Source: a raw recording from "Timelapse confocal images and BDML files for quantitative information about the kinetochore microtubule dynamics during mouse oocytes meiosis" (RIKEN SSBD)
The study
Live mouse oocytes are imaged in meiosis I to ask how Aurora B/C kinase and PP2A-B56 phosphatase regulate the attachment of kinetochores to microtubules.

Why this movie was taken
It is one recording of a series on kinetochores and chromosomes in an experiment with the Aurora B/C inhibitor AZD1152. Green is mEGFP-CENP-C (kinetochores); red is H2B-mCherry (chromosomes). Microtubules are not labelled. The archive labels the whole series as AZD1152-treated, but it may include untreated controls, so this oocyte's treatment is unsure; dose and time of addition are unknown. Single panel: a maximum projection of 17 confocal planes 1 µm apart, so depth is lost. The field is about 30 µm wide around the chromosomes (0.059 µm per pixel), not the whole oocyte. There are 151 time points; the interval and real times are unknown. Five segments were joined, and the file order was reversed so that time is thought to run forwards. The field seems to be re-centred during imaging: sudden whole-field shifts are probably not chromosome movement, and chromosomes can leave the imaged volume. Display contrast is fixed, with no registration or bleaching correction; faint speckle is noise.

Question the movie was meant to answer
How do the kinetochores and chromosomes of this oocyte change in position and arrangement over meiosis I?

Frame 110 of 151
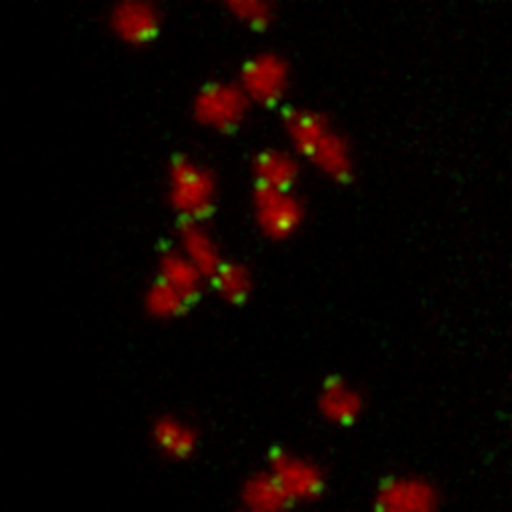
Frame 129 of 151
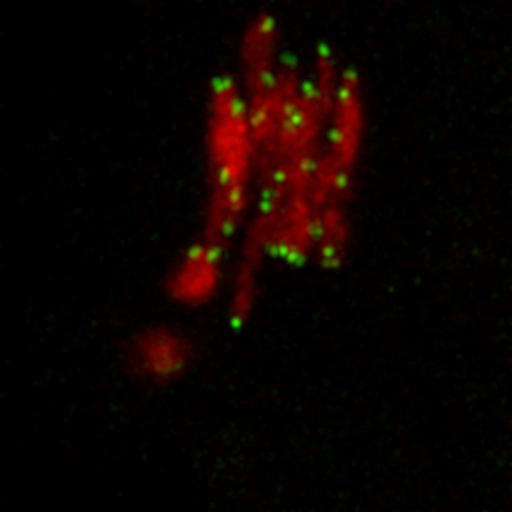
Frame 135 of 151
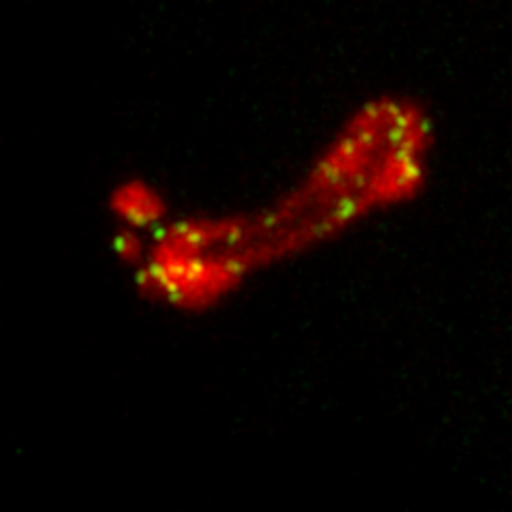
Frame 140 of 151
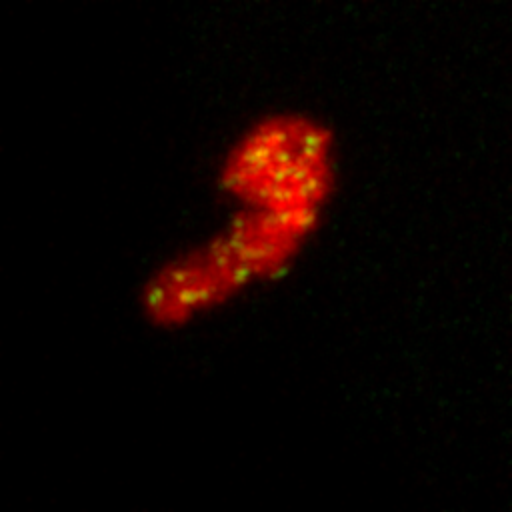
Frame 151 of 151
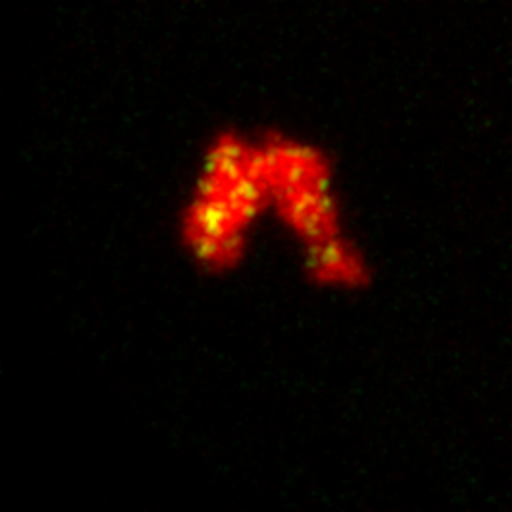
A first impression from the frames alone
Anaphase I reverses: two bridged sets recoil and refill the middle as one mass. Frames show two end masses joined by a thinning bridge (133-138), then a thick bent column at 140 and one folded mass at 142-151. The surface-side mass at 138 holds about a dozen CENP-C foci; by 140 that end is a narrow tail with only a few, so most of the set moved back past the former neck within two steps. Earlier notes saw a polar-body-like bulge retract at the same time. Known work reports polar body retraction when Aurora B/C is blocked in mouse oocytes (PMC3937256). Inference: either the midzone and furrow fail and release the sets, or unresolved chromosome linkages pull them together. The speed of refilling suggests stored tension in the bridge, which the notes treat only as an aid.

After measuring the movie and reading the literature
Dividing egg's chromosome sets come back together
In one mouse egg the two chromosome sets pulled apart, one of them into a small bud, stayed joined by a bridge, and then came back together as the bud was drawn back into the egg.

What cannot be tested comes first: membrane, microtubules, 3D stacks, frame interval and drug status are all missing. What follows is one oocyte of four, and one of the two with an evident bridged anaphase.

This oocyte enters anaphase I with several bivalents far from the plate (frames 121-127). Chromosomes stretch into threads and gather into two equal sets, one in a small bud. The projected distance between them reaches 12.1 um at 134 and holds near 11.1 um at 136-138 while the chromatin neck narrows to about 1 um without visibly parting. From 139 this runs backwards: the neck widens and the distance falls to about 9.6, 7 and 4.2 um by 141, staying at 4-5 um to 151. Amplified haze pictures the bud until 139, shallow at 140, gone from 141. The first reader's main observation holds.

Projection could exaggerate the shortening and could make two overlapping sets look like one. Rotation alone would not remove the bud outline or last 11 frames. Summed red is steady, though in a maximum projection that is only rough evidence. The inferred segment joins lie elsewhere.

Some measurements go against the reading. Haze numbers at the neck flanks do not show a clear furrow; the notches rest on pictures. Slight shortening came before the neck reopened (12.1 to 11.2 um, 134-136). The end body cannot be called mixed or separate: cuts are about even at 141-142 but disagree at 144-148. That most of a set passed the old neck by 140 is not shown, since the neck cannot be followed.

Stored tension is not supported. Three methods give the smallest return step first (1.5-1.6 um), although steady acceleration appears in only two (a check gives 1.6, 2.8, 2.6). In L9 a longer bridge is still lengthening at the last frame, its outcome unseen. L12 collapses without evident anaphase; L13 ends too early.

The simplest account is regression of an incomplete polar body carrying its chromosomes back; the cause is inferred. The nearest paper opened, PMC3937256, reports polar bodies begun then retracted when Aurora B and C are blocked, and likens this to AZD1152. PMC6168559 shows protrusions receding after spindle collapse. The source paper could not be read; only the record was. What is left as new is the finer sequence of kinetochores and neck in a single oocyte, so the finding scores low.

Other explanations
1. Linked chromosomes pull the sets together. For: bridge never visibly parts, stretched threads at 129-135, slight shortening at 134-136. Against: distance then holds at 136-138 while the neck thins; first return step is the smallest by three methods; L9 has a longer bridge and keeps separating (1 of 2 bridged anaphases did not return while filmed). Not tested by cutting. Main driver 0.15; contributor 0.4.
2. Anaphase spindle collapse with the protrusion receding, as in PMC6168559 under flavopiridol. Untested, microtubules unlabelled; compatible with the best explanation. Initiating step 0.25.
3. Projection: the dumbbell rotates into z, or sets overlap in depth. For: maximum projection hides depth, and its summed red does not strictly measure total chromatin. Against: compact state lasts 11 frames and the bud outline disappears too. As the whole account 0.07; as part of the apparent shortening 0.3.
4. Segment join or time gap. Joins inferred near 121; intermediate shapes at 139-140. 0.03.
5. Phototoxicity or general sickness stopping cytokinesis. Not excluded. 0.2.

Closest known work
Nearest, PMC3937256 (opened, passages): mouse oocytes with AURKC-DN, blocking Aurora B and C, 'began to extrude PBs, but failed to complete cytokinesis and subsequently retracted the PBs' (caption of Fig. 8A and Movie S4, H2B-mCherry, every 20 min; about 95% affected), said to be reminiscent of ZM447439 and AZD1152. Same: organism, division, outcome, chromosome label. Differs: no kinetochore foci and no neck or set-distance timing in the passages read; drug status here unknown. Left as new: only that finer sequence, in one oocyte.
PMC4534787 (opened, passages): review citing Yang 2010 for cytokinesis failure and polyploid oocytes with kinase-dead Aurora C. Yang 2010 (PMC2903667) could not be opened.
PMC6168559 (opened, passages): protrusion recedes in 4 of 4 oocytes whose spindle collapsed after flavopiridol; also notes that Aurora B/C disruption allows protrusion but furrowing fails. Differs: CDK inhibitor, early spindle.
PMC3878103 (opened, passages): paprotrain stops cytokinesis; no return of sets in the passages.
PMC10979585 (opened, passages): KIFC3 antibody, no midzone, cytokinesis failure; no return of sets in the passages.
PMC3655170 (opened, passages): CK1alpha perturbation, chromosomes fail to separate; not a return.

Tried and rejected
Cuts along the axis after 140 and the chord cut at 146-148 jump between a lobe junction and a tail; not used to claim mixing or separateness. Flank-haze numbers fail to show the furrow and are contaminated by chromosome blur after 140; only the picture of the outline is used. Stored-tension reading rejected as unsupported. Axis analysis of L12 is unreliable on scattered chromosomes at 86-87. L9 distances are lower bounds since a set touches the field edge from 118. The last search was refused, so the literature search is not exhaustive.

